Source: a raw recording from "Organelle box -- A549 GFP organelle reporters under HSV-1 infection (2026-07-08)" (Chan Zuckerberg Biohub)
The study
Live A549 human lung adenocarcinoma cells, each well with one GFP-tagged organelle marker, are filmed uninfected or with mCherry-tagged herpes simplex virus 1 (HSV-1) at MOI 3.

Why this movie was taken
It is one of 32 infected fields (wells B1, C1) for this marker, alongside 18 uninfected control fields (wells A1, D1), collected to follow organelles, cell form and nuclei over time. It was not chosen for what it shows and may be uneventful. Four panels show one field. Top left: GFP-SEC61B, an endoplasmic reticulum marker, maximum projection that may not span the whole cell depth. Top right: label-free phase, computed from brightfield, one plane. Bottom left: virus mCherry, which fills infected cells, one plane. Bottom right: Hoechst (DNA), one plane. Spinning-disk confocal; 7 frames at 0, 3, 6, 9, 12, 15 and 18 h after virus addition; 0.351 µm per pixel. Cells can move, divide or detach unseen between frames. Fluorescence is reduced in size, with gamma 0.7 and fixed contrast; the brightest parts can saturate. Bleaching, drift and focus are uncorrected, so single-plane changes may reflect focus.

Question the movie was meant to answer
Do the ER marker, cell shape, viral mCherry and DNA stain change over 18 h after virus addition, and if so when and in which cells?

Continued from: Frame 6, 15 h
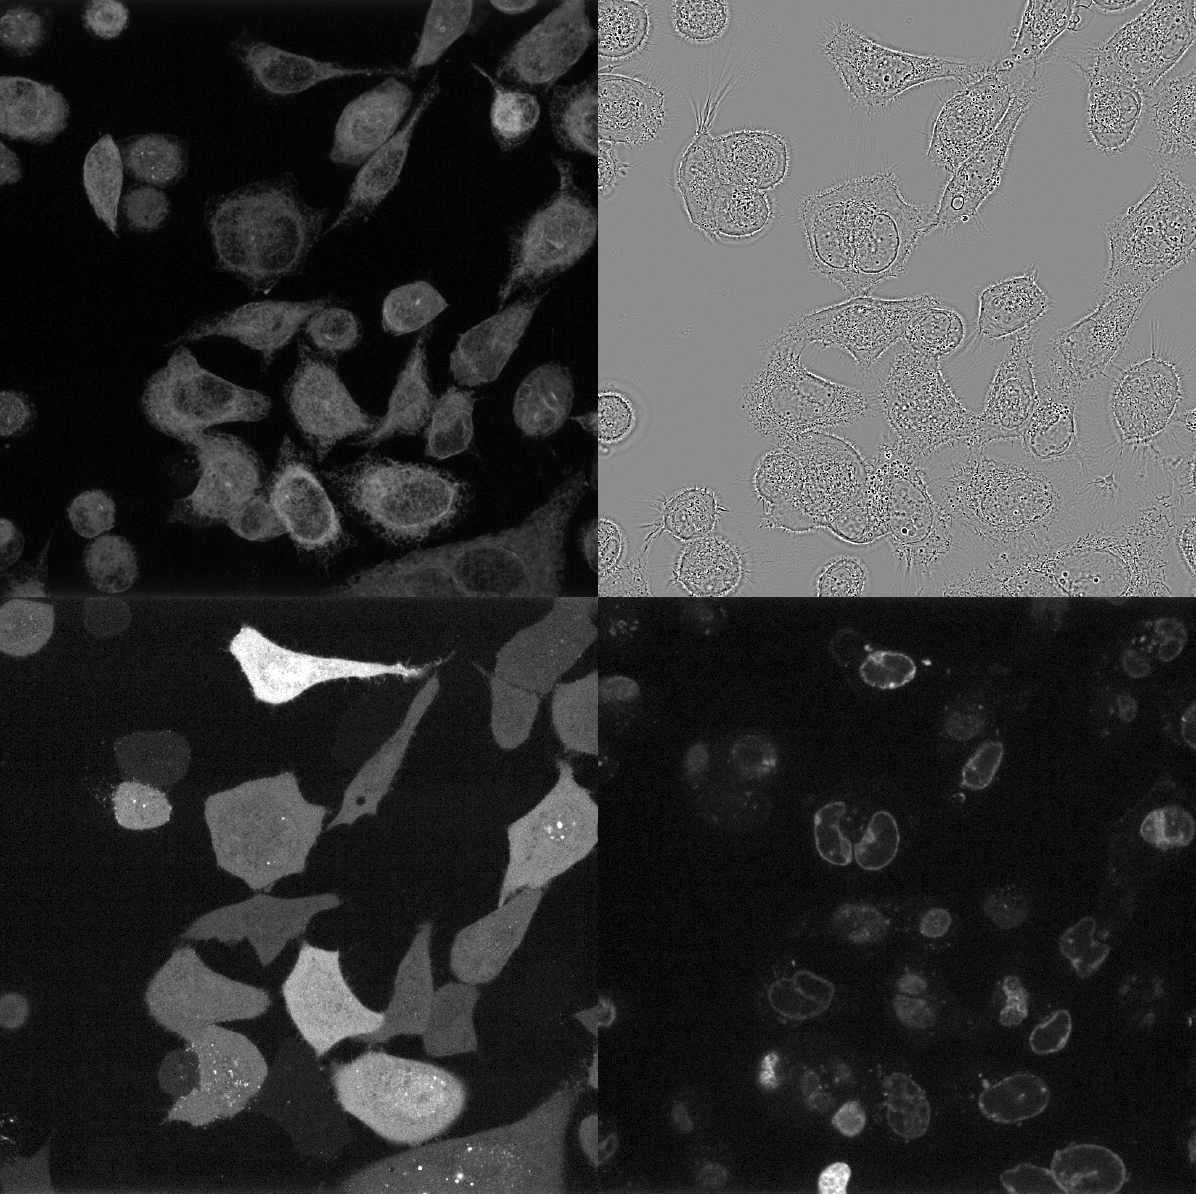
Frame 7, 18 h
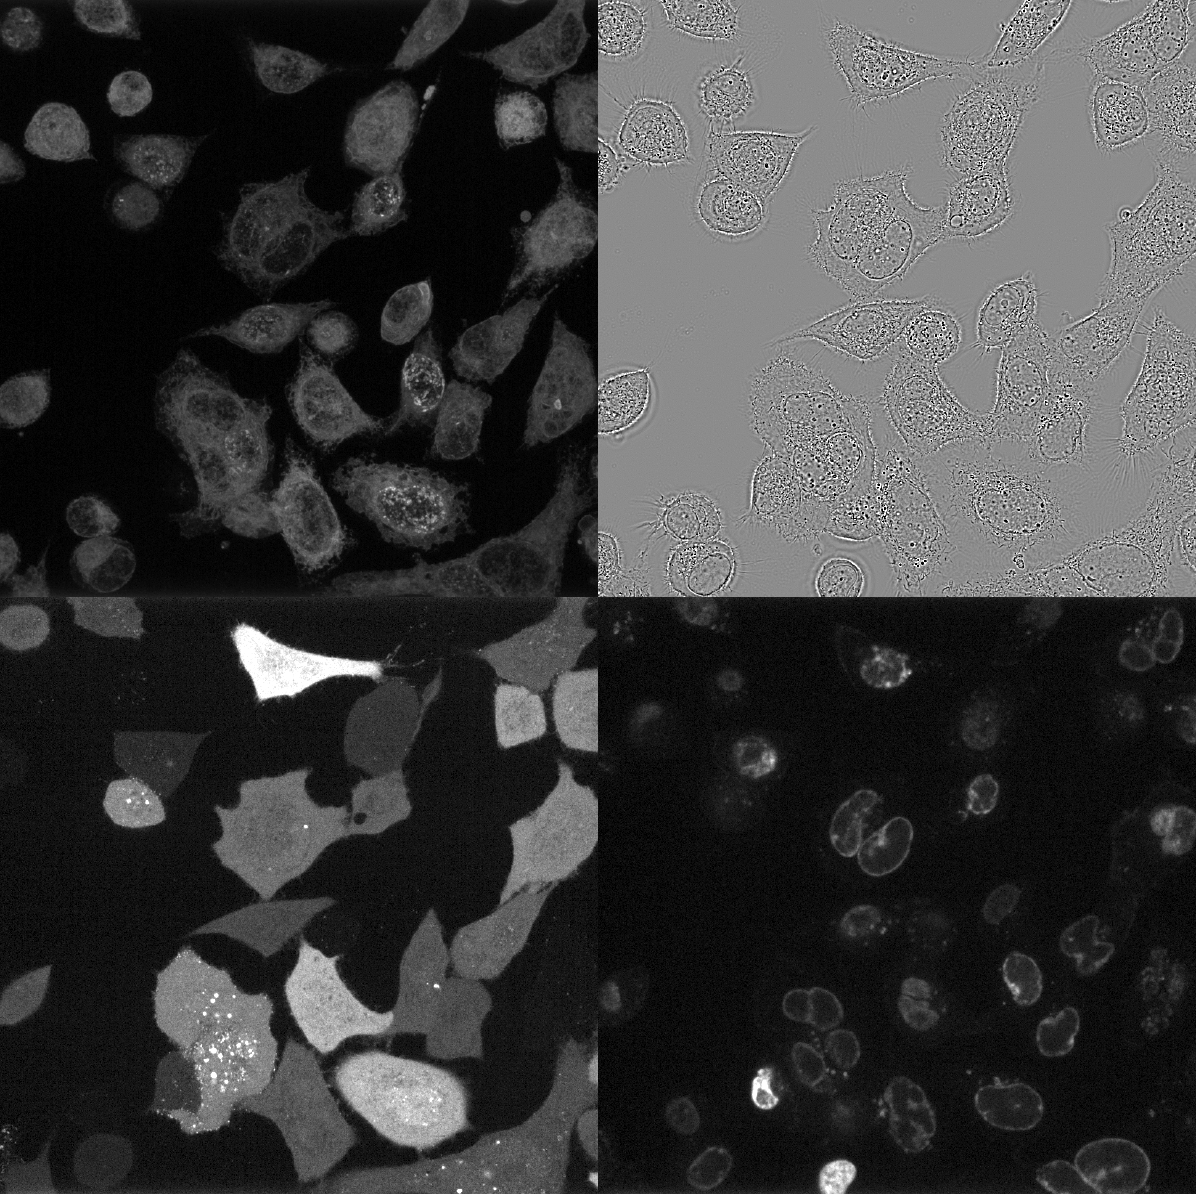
Infected cells now show a distinctive ER change. Bright GFP-SEC61B foci lie over the nuclei of several mCherry-positive cells, most strongly two in the lower island and the formerly tapered upper cell, now compact. Other infected fields develop the same foci from 12–15 h, whereas uninfected nuclei lack such dense clusters. Brightness of mCherry does not predict them: the brightest leader has only weak foci. HSV-1 is known to distort nuclear membranes during capsid exit, so folded nuclear envelope or clustered ER is plausible; the projection cannot place them inside the nucleus.

The two touching lower-island cells have probably fused fully: their boundary has vanished from the mCherry, which is nearly even across both and surrounds a nuclear pair and a deeply lobed nucleus, with enlarged puncta. Viral glycoproteins can drive such fusion, but tight overlap remains possible.

Expression still spreads: the oval upper cell and a late lower-island cell have brightened about sixfold. Rimmed chromatin persists in many nuclei. The rounded right-hand cell, still barely mCherry-positive, has respread with many small nuclei and no division, which suggests it slipped out of a failed mitosis; an uninfected cell also became multilobed, so infection need not be the cause.

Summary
HSV-1 depends on the host nucleus for DNA replication and on the ER for membrane proteins. Infection appears here as a staggered cascade. At 0 h, A549 cells are mostly flat, with lacy ER, textured nuclei and no mCherry. By 3 h several have retracted, before any reporter is visible, and by 6 h cell-covered area has shrunk by about a fifth while uninfected fields spread. Faint mCherry appears in four cells at 6 h. Those leaders are strong by 9 h as a second group appears, and more cells join through 18 h. From 9 h, DNA shifts to the nuclear edge. By 15 h several infected nuclei have thin, smooth rims, probably because replication compartments fill the interior, as known from other work (PMC6832731). mCherry puncta, seen in two cells at 9 h, later become larger or more numerous in some cells. By 18 h, GFP-SEC61B foci lie over several infected nuclei, two neighbours have probably fused, and one barely mCherry-positive cell has probably left a stalled mitosis with many small nuclei. Some cells respread after contracting, and no general lysis is visible.

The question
The movie answers it largely. mCherry is clearest: it is absent at 0–3 h, first visible at 6 h in four leaders, and present in about 60% of the cell-covered area at 12 h and 80–84% at 15–18 h. DNA changes are also clear: distinct rims appear in 2 of 19 scored nuclei at 9 h and about half at 15–18 h, against 0–3 of about 25 in each uninfected field, although out-of-focus nuclei cannot be scored. Shape changes from 3–6 h, before most cells show mCherry. All three infected fields examined, from two wells, contract by 6 h, while all three uninfected fields spread. Contraction is therefore linked to infection or inoculum at field level, but does not identify mCherry-positive cells one by one. The ER marker keeps its network through 15 h, when a few foci appear in one cell; strong foci come at 18 h and only in some infected cells. Three-hour gaps limit timing and cell tracking.

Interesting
1. Two lower-island neighbours probably fuse. Between 12 and 15 h one goes from undetectable to within about 10% of the other's mCherry as they touch; by 18 h signal is nearly even and spread-out puncta lie among their nuclei. This could be glycoprotein-driven fusion. Confidence is moderate, since overlap is possible. Test with membrane dye, faster 3D imaging, mixed cytoplasmic labels and a fusion-defective virus.

2. ER foci do not track mCherry brightness: moderately positive cells have strong ones, but the brightest leader has only weak ones. They recur in other infected fields, but comparable dense clusters were not seen in controls. They could mark nuclear-envelope folding linked to capsid exit, or clustered ER. The foci are clear; their nature is uncertain. Test with z-stacks, lamin and capsid labels, electron microscopy and a mutant lacking the nuclear egress complex.

3. The large binucleate cell contracts before detectable mCherry, then respreads while infected, with rims in both nuclei. Early infection may loosen adhesion reversibly. The reversal is clear; its cause is unknown. Test with mock inoculum, UV-inactivated virus and focal-adhesion imaging.

4. The right-hand cell keeps scattered DNA clumps from 12 to 15 h, then respreads undivided with many small nuclei. A similar weakly mCherry-positive cell in another infected well keeps condensed DNA while rounded, then respreads. ICP0 can break centromeres and stall mitosis (PMC3447814), but a multilobed uninfected cell shows that virus is not required. Test with centromere labels and an ICP0 mutant.

